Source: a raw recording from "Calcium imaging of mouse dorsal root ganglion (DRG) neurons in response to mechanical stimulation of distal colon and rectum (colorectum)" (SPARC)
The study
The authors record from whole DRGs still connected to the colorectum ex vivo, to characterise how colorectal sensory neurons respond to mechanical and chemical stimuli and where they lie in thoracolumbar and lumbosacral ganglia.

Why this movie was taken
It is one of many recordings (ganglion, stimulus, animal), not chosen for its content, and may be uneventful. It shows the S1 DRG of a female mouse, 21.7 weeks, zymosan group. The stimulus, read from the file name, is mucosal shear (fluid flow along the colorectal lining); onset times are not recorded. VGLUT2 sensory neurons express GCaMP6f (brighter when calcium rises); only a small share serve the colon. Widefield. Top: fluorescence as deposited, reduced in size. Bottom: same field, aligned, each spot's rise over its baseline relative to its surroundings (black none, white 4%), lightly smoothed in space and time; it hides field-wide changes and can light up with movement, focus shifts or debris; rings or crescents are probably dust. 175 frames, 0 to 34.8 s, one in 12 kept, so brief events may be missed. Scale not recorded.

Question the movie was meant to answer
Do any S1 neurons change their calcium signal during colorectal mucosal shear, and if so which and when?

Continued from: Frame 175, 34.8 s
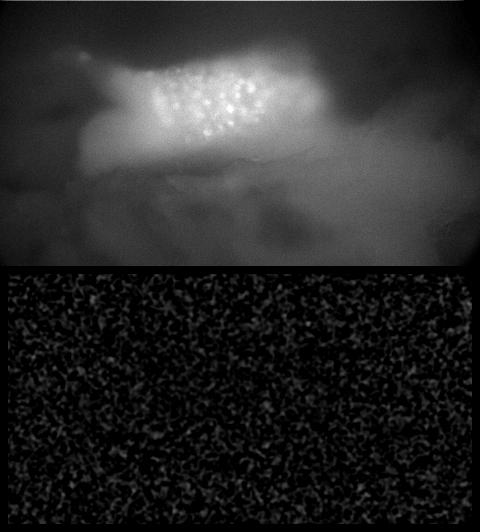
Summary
Sensory neurons of the S1 ganglion turn force on peripheral endings into spikes. When spikes invade the soma, voltage-gated channels admit calcium and GCaMP6f brightens. Pumps and buffering then restore rest.

Three S1 neurons changed their calcium. A neuron at the long edge of the cell-body region was probably clearing calcium from earlier firing when the movie began, fired singly at 4.2 and 10.2 s, then repeatedly from 11.0 s, with renewed discharges near 15.2, 19.6, 20.8, 24.2, 24.8, 29.8 and 32.2 s. From 10.2 s it never fully returned to rest, and about a quarter of its largest rise remained at 34.8 s. A neuron near the tapered end fired once at 6.0 s and was at rest by about 7.8 s. A third, weak cell near the opposite long edge brightened at 5.4 to 6.4 s and again, in the same place, at 23.6 to 24.6 s. The other resolved somata stayed quiet.

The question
Yes, S1 neurons changed their calcium signal, but whether shear caused it is only partly answered. The long-edge neuron is certain: its rises are abrupt, fixed in place and far beyond the scatter of other somata in the raw fluorescence. The tapered-end neuron is clear but fired only once. The third is weak but repeated. Shear-responsive mucosal afferents do occur in S1, making up about a fifth of its mechanosensitive colorectal afferents in earlier work [PMC6513768]. However, the long-edge neuron fired from early on, so a sharp onset of response cannot be set, and 11 s marks only a rise in rate. In another recording of this ganglion, during probable distension, a soma at the same position also fires sparsely and then repeatedly, so the pattern is not specific to shear. Spontaneous firing is therefore a strong alternative. Deep or dim cells could be missed.

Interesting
1. The long-edge neuron's early rises at 4.2 and 10.2 s are nearly equal, and its larger signals build from steps of similar or smaller size. These may be single spikes that stack, as GCaMP6f can follow individual spikes up to about 4 Hz in DRG somata [PMC6513768]. The steps are certain, their spike count a guess. Simultaneous intracellular or nerve recording would settle it.

2. Its grouped discharges begin at irregular intervals of about 4 to 6 s from 11 s on. This could be slow rhythmic excitability in a sensitised afferent, or uneven flow or colonic movement. Spontaneous calcium transients in inflamed-paw afferents stopped when lidocaine blocked the nerve between the inflamed site and the ganglion [PMC11017743]; blocking the pelvic nerve here, with flow off and on, would separate peripheral drive from firing that starts in the ganglion.

3. Calcium falls with a time constant near 1 s after an isolated discharge but about 2.5 to 3.5 s after most repeated ones. Undetected spikes could slow the fall, or a larger load could outpace buffers and pumps. The difference is measured, its cause unknown. Imaging at the full frame rate would reveal hidden spikes, and evoking known spike trains would test clearance directly.

